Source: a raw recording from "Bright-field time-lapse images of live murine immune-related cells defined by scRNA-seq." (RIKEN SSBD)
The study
The depositors filmed single live mouse cells without labels, then isolated each with an automated cell picker and assigned its type by single-cell RNA sequencing. One set covers three cell lines (T cell, leukemia, hematopoietic progenitor), apparently imaged as a mixture (inferred from the file name); another covers primary blood CD4+ T, CD8+ T and B cells.

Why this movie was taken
It is one of many recordings linking a cell's appearance and behaviour to its sequenced type, and was not chosen for any event. This cell was typed as the leukemia line. No treatment or control is recorded; medium, temperature and substrate are unknown. Greyscale bright field, one focal plane, Nikon Ti2-E inverted microscope, 20x objective; brightness is optical contrast and depends on focus, not a reporter. There are 30 frames, 1 min apart, 0 to 29 min, with none dropped or averaged. The field is a 32 x 32 µm crop, enlarged 4x to 0.08 µm per pixel, so fine texture is limited by the original 0.32 µm pixels. The crop appears re-centred on the cell in each frame, so travel cannot be measured and surroundings may shift. Any other cell in view is of unknown type.

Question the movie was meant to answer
What do the shape, outline and internal texture of this cell look like over about half an hour, and do they change?

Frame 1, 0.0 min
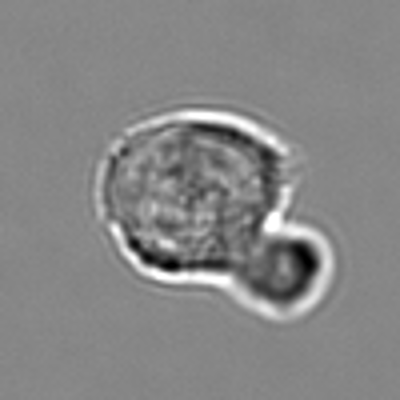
This is a single mouse leukemia-line cell, unlabelled, so everything visible comes from how its membrane, cytoplasm and organelles bend light. Blood-lineage cells like this one generally have a large nucleus in a thin shell of cytoplasm. An actin-myosin cortex under the membrane sets their shape: where it pushes, the edge ruffles or extends; where it contracts or detaches from the membrane, the cell can pinch, form a rear uropod or bleb. The recording asks whether shape and texture hold steady or change over half an hour in a cell whose type is known from its RNA.

At the start, the cell is clearly asymmetric. Its main body, roughly 13–15 µm across, has a mottled interior, probably nucleus and organelles overlapping, with no distinct nuclear border or condensed chromosomes resolved. A rounded lobe about 6 µm wide joins it through a broad neck, with a sharp cleft on one side and a smooth, continuous contour on the other. That continuity favours a protrusion of the same cell, such as a uropod or large bleb, but a small adhering cell or fragment remains possible. The edge is active in two places: beside the cleft the rim gives way to a faint, frayed fringe, perhaps a thin ruffle, and broadly opposite the lobe a longer stretch of rim is thin and beaded. Whether the lobe retracts, moves or persists should help separate these readings.

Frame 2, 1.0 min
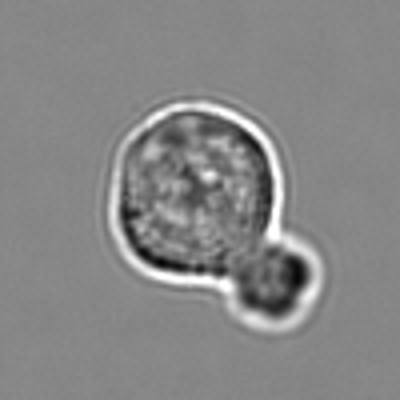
Within a minute the cell pulls in its irregular margin and rounds up. The frayed fringe beside the cleft is gone, replaced by a smooth, unbroken edge, and the slightly elongated main body is now nearly circular, about 14 µm across. A minute is fast enough for actin turnover and cortical contraction, so the cell has probably withdrawn a thin ruffle while cortical tension evened out its shape, although the fringe could also have moved out of the focal plane.

The lobe persists at about the same size, but its outer edge is now gently scalloped and a notch has formed on its formerly smooth side. The lobe is therefore indented on both sides, which weakens the earlier argument from a continuous contour. Still, no bright boundary crosses the neck, which remains about 5–6 µm wide, so a protrusion remains the likelier reading. The scalloping suggests an active or buckling surface. The mottled interior has rearranged, probably through organelle movement, cell rotation or a focus shift.

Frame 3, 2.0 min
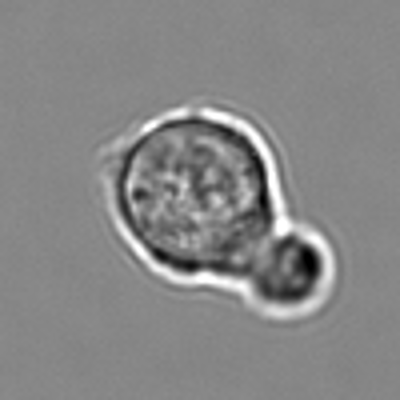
The cell has lost its rounded shape and become polarised along the axis through the lobe. The main body now tapers into the neck, with granular cytoplasm filling the taper, while a faint, frayed fringe reaches about 2 µm beyond the rim on the side opposite the lobe. Its low contrast suggests a thin membrane sheet, probably an actin-driven ruffle or small lamellipodium. If so, the rounding at 1 min was a brief pause in edge activity rather than a settled state.

A thin sheet opposite a rounded lobe resembles the front and uropod of a motile leukocyte, which supports reading the lobe as part of this cell, although re-centring prevents any test of migration. The lobe's scalloped edge has smoothed while its size and neck width stay similar, so it is neither clearly retracting nor pinching off. A shallow new dent in the flank nearby could reflect local cortical contraction or simply the body reshaping. An attached small cell is still not excluded.

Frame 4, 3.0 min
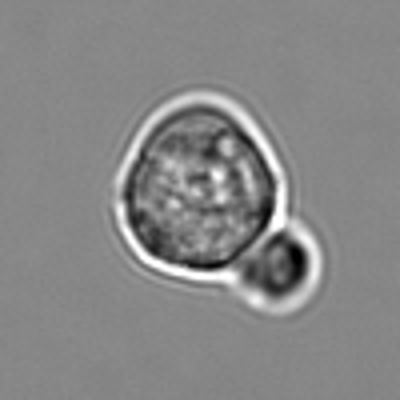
The cell withdraws its taper and closes off its contour against the lobe. The granular cytoplasm that reached into the neck has pulled back, and a continuous dark edge with a thin bright line now runs between body and lobe, where no boundary was visible before. A small attached cell or fragment would look like this, but the closed edge is weak evidence for one: in another cell of this leukemia line filmed the same way, a similar dark edge crosses the base of a finger-like lobe as the body rounds up, although that neck is open a minute before and a minute after. The body bulging over a narrowed or tilted neck would therefore also explain it. The lobe keeps its size, between 5 and 6 µm, so it has not visibly emptied into the body.

The fringe opposite has also disappeared, so the front-and-uropod polarity was not sustained. The body is now a blunt, rounded triangle, suggesting uneven cortical tension or renewed spreading. Brighter spots inside may be vesicles or droplets, or the result of a small focus change.

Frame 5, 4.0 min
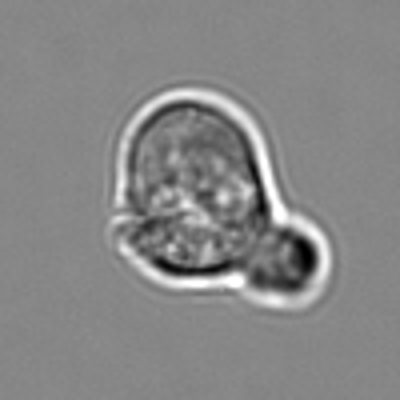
The cell reorganises into a smooth dome and a granular base, and the base joins the lobe again. The dark edge that separated body from lobe at 3 min is gone, and mottled cytoplasm now runs through a neck about 6 µm wide. The apparent closure was therefore transient, probably a fold, a brief constriction or a tilt of the neck, and a protrusion of the same cell is again the better reading, though an overlapping small cell could still mimic continuity.

On the flank opposite the lobe, a sharp notch has opened above a small pointed corner, and an irregular line runs inward from it between dome and base. Local actomyosin contraction or a membrane fold could produce this within a minute. The dome's finer texture suggests that it holds much of the nucleus, or organelle-poor cytoplasm, while granules gather toward the lobe. Division is unlikely to explain the notch, since no condensed chromosomes are resolved.

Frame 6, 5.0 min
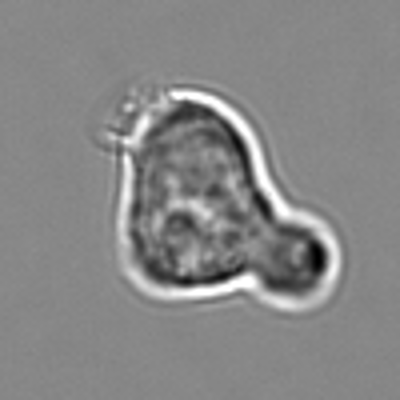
The cell repolarises, putting out a new ruffle at the end opposite the lobe. A frayed fringe with small bright points now breaks about 6 µm of the smooth dome edge and reaches roughly 2–3 µm outward, probably actin-driven folds or short spikes of membrane. It resembles the fringe at 2 min and again lies opposite the lobe, so the front-and-rear axis I thought was lost at 3 min may persist while protrusion switches on and off. Migration still cannot be tested.

The flank notch and the line running in from it have gone, leaving a nearly straight edge, so they were a passing fold or contraction rather than a division furrow. The body tapers smoothly into the lobe, and even-textured cytoplasm crosses a neck still about 5 µm wide with no boundary. This strengthens the uropod-like reading. Granules no longer form a distinct basal band, through mixing, rotation or a focus change.

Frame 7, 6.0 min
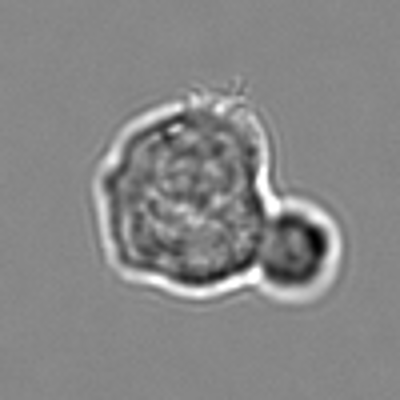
The cell shortens and broadens, and its ruffling edge no longer sits opposite the lobe. The frayed fringe now lies roughly a quarter of the way round the perimeter from the lobe, with fine projections about 1–2 µm long, while its former site has a continuous rim. Actin assembly may have travelled along the edge, or one ruffle collapsed as another formed; one-minute sampling cannot separate these, and rotation of the body could contribute. This weakens my 5 min suggestion of a persistent front-and-rear axis.

The mid-body widens from about 10 to 12–13 µm as the taper pulls back, leaving an angular outline with shallow dents, probably from uneven cortical tension. The lobe becomes a rounder ball on a somewhat narrower neck, about 4–5 µm wide. Grey cytoplasm still seems to cross it, but the body edge partly closes in as at 3 min. Such partial closure accompanies rounding of the body, so it does not by itself argue against a protrusion of this cell, although an attached cell is not excluded. The finer internal mottling could reflect organelle rearrangement or a focus change.

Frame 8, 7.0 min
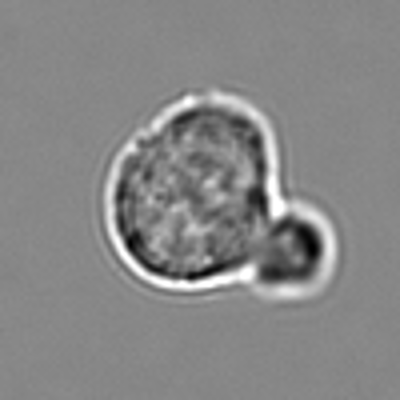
The cell draws in its ruffle and rounds up again, as it did between 0 and 1 min. The spiky fringe is reduced to slight roughness on a nearly continuous rim, and the angular flank and shallow dents have become a smooth curve. Withdrawal of actin-supported folds with more even cortical tension would explain this, so the cell seems to alternate between ruffling and rounding within minutes. A small break in the rim, about 1–2 µm across, now lies roughly opposite the lobe; it could be a collapsing fold or a new site of protrusion.

The lobe loses its ball shape and broadens toward the body, while the neck stays about 5 µm wide. Even grey cytoplasm crosses it and the partial closure has faded, favouring a protrusion of this cell over an attached one, although overlap could still hide a boundary. The lobe has not clearly emptied into the body. The altered mottling could reflect organelle movement, rotation or focus.

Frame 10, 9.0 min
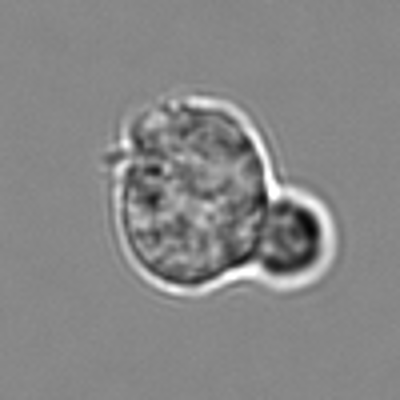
The cell restarts its edge activity and again closes its outline against the lobe. By 8 min a faint, frayed sheet had formed on the side broadly opposite the lobe, while a small tuft still marked the site, a quarter of the way round, where the cell ruffled at 6 min. By 9 min that sheet is gone, and a blunt process about 2 µm long projects from a notch directly opposite the lobe, beside a thin-rimmed bulge about 5 µm wide. Actin-driven protrusion probably collapses and restarts at neighbouring sites, although the bulge could be a small bleb. The recurrence near this side partly revives the front-and-rear axis I doubted at 6 min.

The body had tapered openly into the lobe at 8 min, with granular cytoplasm filling a wide neck. Now a curved dark edge separates them, as at 3 min. A boundary that comes and goes as the body tapers and rounds fits a uropod whose neck constricts, tilts or is overhung by the body; an attached small cell remains possible. An ordinary bleb is less likely, since the cortex in other cells re-forms and retracts a bleb within a few minutes (PMC5709380) and this lobe has persisted for nine.

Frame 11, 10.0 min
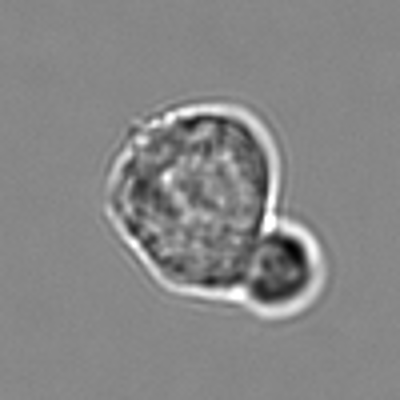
The cell swaps its blunt process for a low, beaded edge and becomes angular. The process and notch are gone; small bumps now roughen about 4–5 µm of rim, and beside them a thin-rimmed corner stands clear of the granular interior by about 1–2 µm. That gap suggests a membrane sheet or shallow bleb from which organelles are excluded. The nearly straight flank below the corner could reflect cortical tension drawn between the corner and the base. The rough edge and the lobe have shifted the same way round, so some of this could be rotation of the whole cell; both still lie on broadly opposite sides.

The separation at the lobe persists but changes form: the body's dark edge fades in the middle, while a pale curved margin, bulging toward the body, makes the lobe look nearly complete. A small attached cell would look like this, but so would a rounded knob whose neck is narrowed or tilted, because light bends around its whole margin. The contact remains about 5 µm wide, and a constricted uropod is still the simpler reading.

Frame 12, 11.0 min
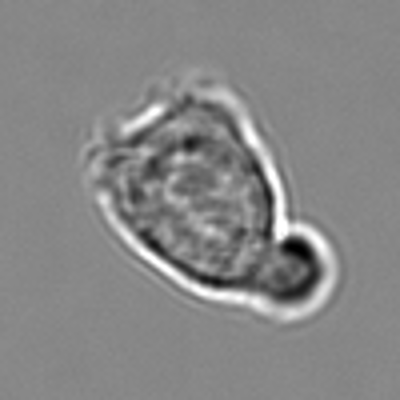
The cell polarises more strongly than at any earlier point, spreading a broad ruffling front opposite the lobe and narrowing toward it. The low beaded edge has become two frayed patches, each reaching about 2 µm outward, at the corners of a blunt front roughly 11–12 µm across. A straight, smooth rim about 4 µm long separates them. Actin assembly probably drives these folded sheets at both corners while the stretch between stays taut or is briefly inactive. The flanks have straightened and converge toward the lobe, consistent with cortical tension along the sides.

The pale margin that nearly completed the lobe has faded, and even grey cytoplasm again crosses a neck about 5 µm wide, with one flank running smoothly into the lobe. Open necks have repeatedly coincided with a tapered, polarised body, as expected of a uropod that constricts and reopens. An attached cell pulled into line remains possible, and migration still cannot be tested.

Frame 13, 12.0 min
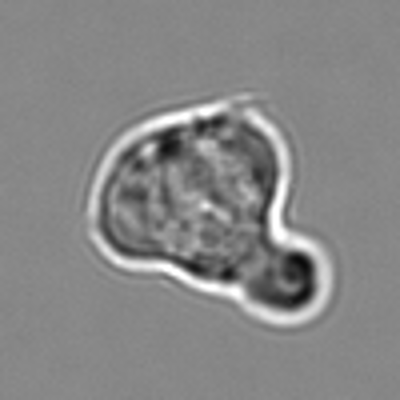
The cell trades its two frayed corners for smooth, rounded bulges, broadening at the front while it pinches in toward the lobe. The patch on one side has become a full, continuous curve, and on the other side the straight flank now swells outward before curving in at the neck. Edge activity shrinks to a small break in the rim with a thin spike or sheet edge about 2 µm long; it lies not opposite the lobe but on the cleft side, about a third of the way round from it. Ruffles probably collapsed as cortical contraction at the flanks pushed cytoplasm forward, though rotation or relaxation of the front could contribute. The bulges are too broad and granular to read simply as clear blebs.

The lobe remains 5–6 µm wide and its neck 4–5 µm, with grey cytoplasm crossing and no boundary. The sharp cleft has opened into a smooth curve, further favouring a uropod-like protrusion. However, this neck stays open beneath a broad, largely unruffled front, so an open neck does not require the tapered, ruffling shape seen at 11 min.

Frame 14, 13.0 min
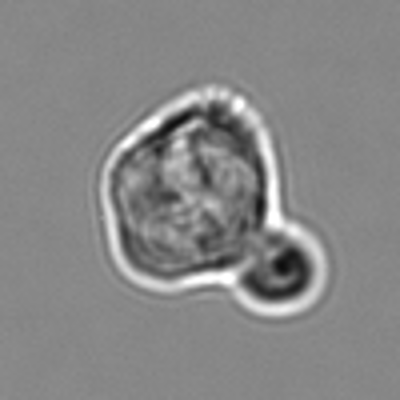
The cell draws in the two broad bulges formed at 12 min and becomes a compact, angular body, while its edge stays active where the single spike stood. The flank beside the cleft flattens into a nearly straight edge, probably as cortical tension rises there. Several bright beads now replace the spike, roughening about 3–4 µm of rim on the cleft side, about a third of the way round from the lobe. They are probably short actin-rich folds or spikes. They lie clearly nearer the lobe than the beaded edge at 10 min, so protrusion has moved away from the pole opposite the lobe rather than returning to it.

At the lobe, the cell's lower edge runs partway across the neck and the lobe becomes rounder, but grey cytoplasm still fills a gap of about 2–3 µm, as expected if a protrusion's neck constricts or tilts while the body compacts; an attached cell is not excluded. Inside the lobe, the dark margin now curls inward to a dark core partly ringed by a pale crescent, perhaps a fold or a dense inclusion, or diffraction in a thick knob. Faint curved lines inside the body could mark the margin of a large nucleus, though refocusing or edge diffraction could produce them too.

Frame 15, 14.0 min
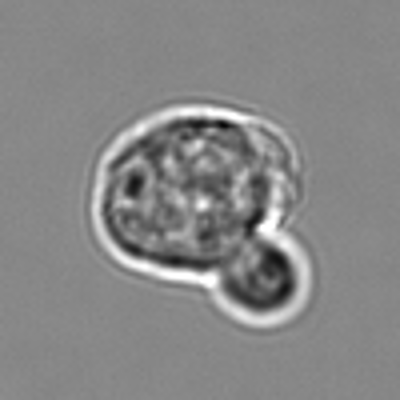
The cell now protrudes from the flank next to the lobe. A pale, thin-rimmed apron about 9 µm long reaches 2–3 µm past this flank, which was smooth and nearly straight at 13 min, and the beaded stretch of rim beyond it has smoothed. Since 11 min, edge activity has stepped along the cleft side toward the lobe, from the broad front through the spike and beads to this apron, although separate one-minute events could give the same impression. The old body margin persists beneath the apron, and granules stay largely behind it. This fits either a thin actin-driven sheet or a broad bleb where membrane has lifted off the cortex; its uneven, folded lower part slightly favours a sheet. Because it abuts the lobe, it weakens the idea of a fixed front opposite a uropod.

The body has relaxed from an angular shape to an oval about 13 µm across. Grey cytoplasm crosses a neck gap of about 4 µm again, so the partial closure has eased, although overlap with an attached cell could still mimic continuity. A dark spot with a pale surround, opposite the apron, may be a vacuole or dense granule, or an organelle newly in focus.

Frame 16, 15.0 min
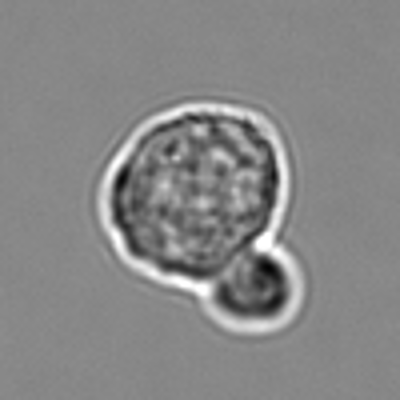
The cell takes back its apron and rounds up, closing its outline against the lobe again. The thin-rimmed apron is gone, and granular cytoplasm now reaches a smooth, continuous rim on that flank. A sheet pulled in by the cortex, or a bleb that regained its cortex and merged with the body, would both do this within a minute. Blebs in other cells typically last about that long, so my slight preference for a sheet at 14 min is no longer well supported. The body is now nearly circular, about 13 µm across, with fine scallops along parts of its edge that may be slack membrane left in small folds.

A nearly straight dark edge about 4 µm long crosses the neck, more complete than at 13 min. The lobe keeps its size but has no matching dark edge on its inner side, so a pinched or tilted uropod and an attached cell partly overlapped by the body both remain possible. The large dark spot has moved, rotated away or left focus.

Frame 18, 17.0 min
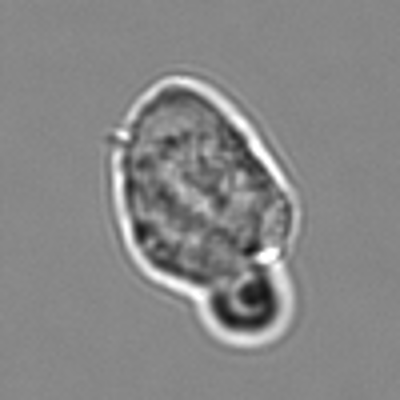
The cell holds its rounded, closed form through 16 min, with only a shallow dent in one flank, then elongates sharply within the next minute. The body goes from about 13 µm across to roughly 16 by 12 µm, with straighter flanks and a finely textured, granule-poor cap opposite the lobe. Uneven cortical tension, squeezing the middle and yielding at the end, could do this.

A pale, thin-rimmed bulge, about 4–5 µm long and 2 µm deep, again opens beside the lobe, like the apron at 14 min, so this may be a recurring weak or protrusive site, as a bleb or sheet. A spike about 1–2 µm long stands on the opposite flank.

The dark neck line breaks and grey cytoplasm fills a gap of about 3 µm, so opening again accompanies elongation. The lobe stays between 5 and 6 µm wide and keeps the dark core and pale crescent it has shown since 13 min, now with stronger contrast. A feature lasting several minutes through open and closed necks is unlikely to be focus flicker; it could be an inward fold, a dense inclusion in a protrusion, or diffraction in a thick knob, so it does not settle the lobe's identity.

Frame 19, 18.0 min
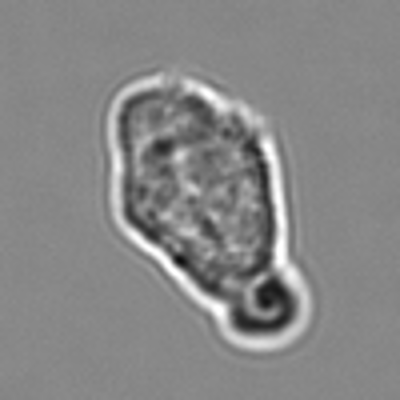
The cell stretches further, to about 18 by 12 µm, its longest form so far, and re-establishes a broad, ruffling front away from the lobe, much as at 11 min. It has taken in the thin-rimmed bulge beside the lobe, leaving a straight, smooth flank, and the single spike has gone. A beaded patch about 4 µm long now roughens one front corner, and a small break interrupts the rim nearby. Actin-driven folds have probably restarted there while cortical tension straightens both flanks into a taper. The bulge's loss within a minute fits either a bleb regaining its cortex or a withdrawn sheet.

At the neck, the body's dark edge curves about halfway across, leaving a grey gap of roughly 2–3 µm. Because the body is clearly tapered, this weakens my link between elongation and an open neck. The lobe's dark core persists, now within a pale curl that also borders the body. Similar dark arcs appear inside a lobe that another cell of this line draws out and takes back, so the curl does not favour a separate cell; a fold or diffraction in a thick, uropod-like knob explains it as well.

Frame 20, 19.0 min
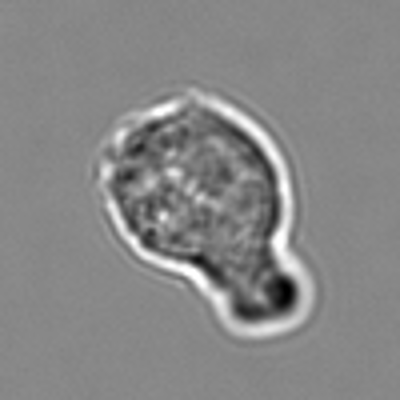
The cell shortens and rounds its main body while drawing the base out into a stalk that runs openly into the lobe. The straight taper has become a near-circle about 13 µm across, with concave shoulders on both sides of a neck about 5 µm wide. Cortical contraction around the base could squeeze cytoplasm into the stalk this way, although the body rounding up away from an anchored rear would look similar.

The dark edge across the neck is gone, and finely mottled cytoplasm reaches the lobe. The lobe's pale curl, present in some form since 13 min, has broken up, leaving two dark patches with a pale gap between them and a blunter end. A curl that dissolves as the neck is drawn out was probably a fold or diffraction, and the stalk is the clearest sign so far that the lobe is a uropod-like part of this cell, though overlap still cannot be excluded.

Ruffling has switched front corners: the beaded patch has smoothed, while a frayed fringe now breaks about 5 µm of the other corner. Coarse granules lie toward that fringe, leaving finer texture near the stalk.

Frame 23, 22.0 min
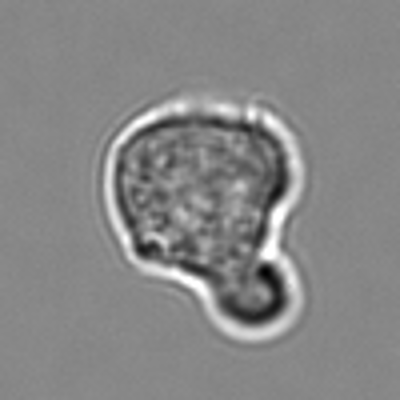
The cell runs through one quick protrusion cycle at the front, then squeezes its flank and refills the taper toward the lobe. The frayed corner shrinks to a row of low beads by 20 min as a looped projection about 2 µm long appears broadly opposite the lobe. By 21 min the beads have smoothed and a ragged fringe about 4–5 µm wide breaks the rim near the loop's site, and by 22 min only a small spike and slight beading remain. Actin-driven folds probably spread there and collapsed, although the first loop could be a small bleb.

Cortical contraction may explain the new concave flank beneath a rounded shoulder. A faint curved line closes the body's base at 20 min but has gone by 22 min, when granular cytoplasm reaches the neck. The lobe's dark margin now forms a stable hook open toward the body, favouring a continuous protrusion, though overlap remains possible.

At 21 and 22 min, a dark patch with a pale border occupies the corner across from the dented flank. Two frames cannot tell a vacuole or dense inclusion from a passing membrane fold.

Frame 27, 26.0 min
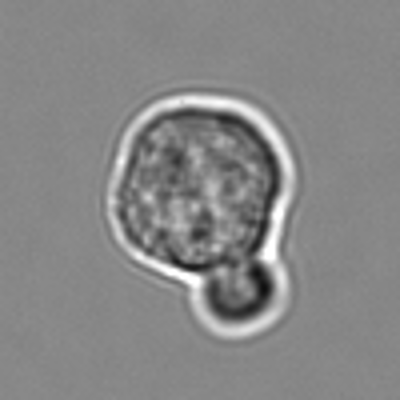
The cell makes one compact protrusion at the front, then goes quiet and rounds up. At 23 min a knob-like process about 3 µm wide and 2 µm high, with a dark centre, stands beside a break in the rim opposite the lobe, either a folded actin-driven ruffle or a small bleb. By 24 min it is gone, and a smooth, continuous rim persists there through 26 min. The dented flank relaxes and, after a brief angular phase at 25 min, the body becomes nearly circular, about 13 µm across, probably as cortical tension evens out.

The neck still varies: grey cytoplasm crosses it at 24 min, a dark edge nearly closes it at 25 min, and a gap of about 2 µm remains at 26 min. The lobe stays 5–6 µm wide and its dark margin keeps its hook open toward the body, so a uropod-like protrusion with a constricting or tilting neck fits better than an attached cell, without excluding one.

The dark corner patch is gone by 23 min, which makes a passing membrane fold or rotation at least as likely as a vacuole.

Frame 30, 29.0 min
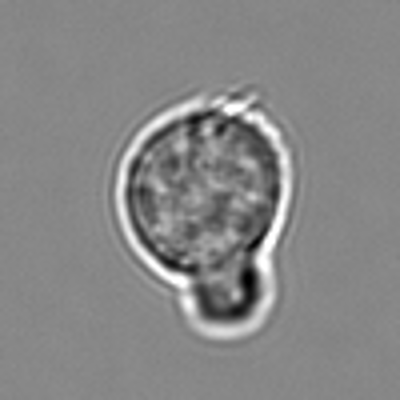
The cell ends its quiet spell and ruffles again at the front. At 27 min it is smooth and rounded, about 13 µm across, with a continuous dark edge across the neck. By 28 min a looped fold and a beaded rim break the front, and the body tapers toward the lobe. By 29 min the loop has given way to a frayed fringe about 4 µm wide with spikes 1–2 µm long, probably actin-driven folds, while the body rounds again.

The neck reopens as ruffling resumes, with grey cytoplasm filling about 4–5 µm, although a faint curved line still continues the body's base. The lobe changes from a ball to a blunt, nearly square-ended stub about 5 µm wide, its dark margin again open toward the body. Reshaping together with the body favours a uropod-like protrusion, but overlap with an attached cell is not excluded.

Over half an hour, shape and texture kept changing within minutes, while the lobe persisted and no division was seen.

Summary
This leukemia-line cell keeps remodelling its edge. Thin ruffles and spikes, probably actin-driven, form and collapse within a minute or two, while cortical tension, inferred from shape alone, probably rounds, tapers or flattens the body. Ruffling lies mostly broadly opposite the lobe (2, 5, 9–11, 19–23, 28–29 min) and sometimes only a quarter to a third of the way round, on the cleft side (6, 12, 13 min, and a patch at 18 min); only at 0 min did a fringe adjoin the lobe. From 11 to 14 min activity stepped along the cleft side toward the lobe. The cell alternated between tapered forms (5, 11, 18 min), the longest about 18 by 12 µm at 18 min, an elongated oval (17 min) and near-circles about 13 µm across (1, 15, 26–27, 29 min). Thin-rimmed bulges, either blebs or membrane sheets, opened beside the lobe at 14 and 17 min, and each was gone a minute later.

The lobe stayed 5–6 µm wide throughout, while its junction with the body appeared open (5, 11, 19, 29 min) or closed (3, 9, 15, 27 min). It is most likely a uropod-like protrusion of this cell: the body drew out a continuous stalk to it at 19 min, and it became square-ended at 28–29 min. Two other cells of this line, filmed the same way, carry similar lobes, with ruffling usually on the far side and a dark edge at the base that comes and goes. An attached cell or fragment is not excluded. No division or lasting loss of integrity was visible.

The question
The movie largely answers the question for this one cell. Shape and outline do change, clearly and repeatedly: the body is a slightly elongated oval with a fringe at 0 min, tapered with a ruffle at 5 min, broad-fronted at 11 min, oval with a bulge at 17 min and nearly circular with a fringe at 29 min. The changes reverse, with no steady trend in shape, and the lobe persists. The interior stays mottled, but its pattern is mostly rearranged from one minute to the next, with partial carry-over between a few neighbouring frames, such as 0–1 and 27–28 min. Organelle movement, cell rotation and focus cannot be separated in one plane, and the nucleus is not clearly resolved. Migration cannot be tested because of re-centring, and one cell cannot show what is typical of the leukemia line.

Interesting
1. Ruffles recur broadly opposite the lobe (5, 11, 29 min), even though the lobe's bearing swings by about 50° between 9 and 29 min. This could be lasting front–rear polarity, as cultured leukemia cells of another kind can adopt spontaneously (PMC7010256), or rotation of the whole cell. The two agree, since a polarised cell that turns carries front and rear with it. Confidence is fairly high for the pattern, which other cells of this line share, and moderate for polarity as its cause. Uncropped tracking with a live F-actin marker and a uropod marker would test it.

2. The junction appears to open and close while the lobe keeps roughly its size (open at 11 and 29 min, closed at 15 min). This could be a constricting neck, a tilting one, or a body that bulges over the neck as it rounds. Confidence is high that its appearance changes, moderate that the lobe belongs to this cell and low about the mechanism. Membrane and nuclear dyes in 3D, plus photobleaching of a cytosolic dye, would show whether cytoplasm is shared.

3. Short-lived bulges form beside the lobe (14, 17 min), perhaps at a weakly attached patch of cortex. Confidence in a special site is low, with two events. Imaging membrane and actin every few seconds would separate blebs, which start without actin, from actin-filled sheets.

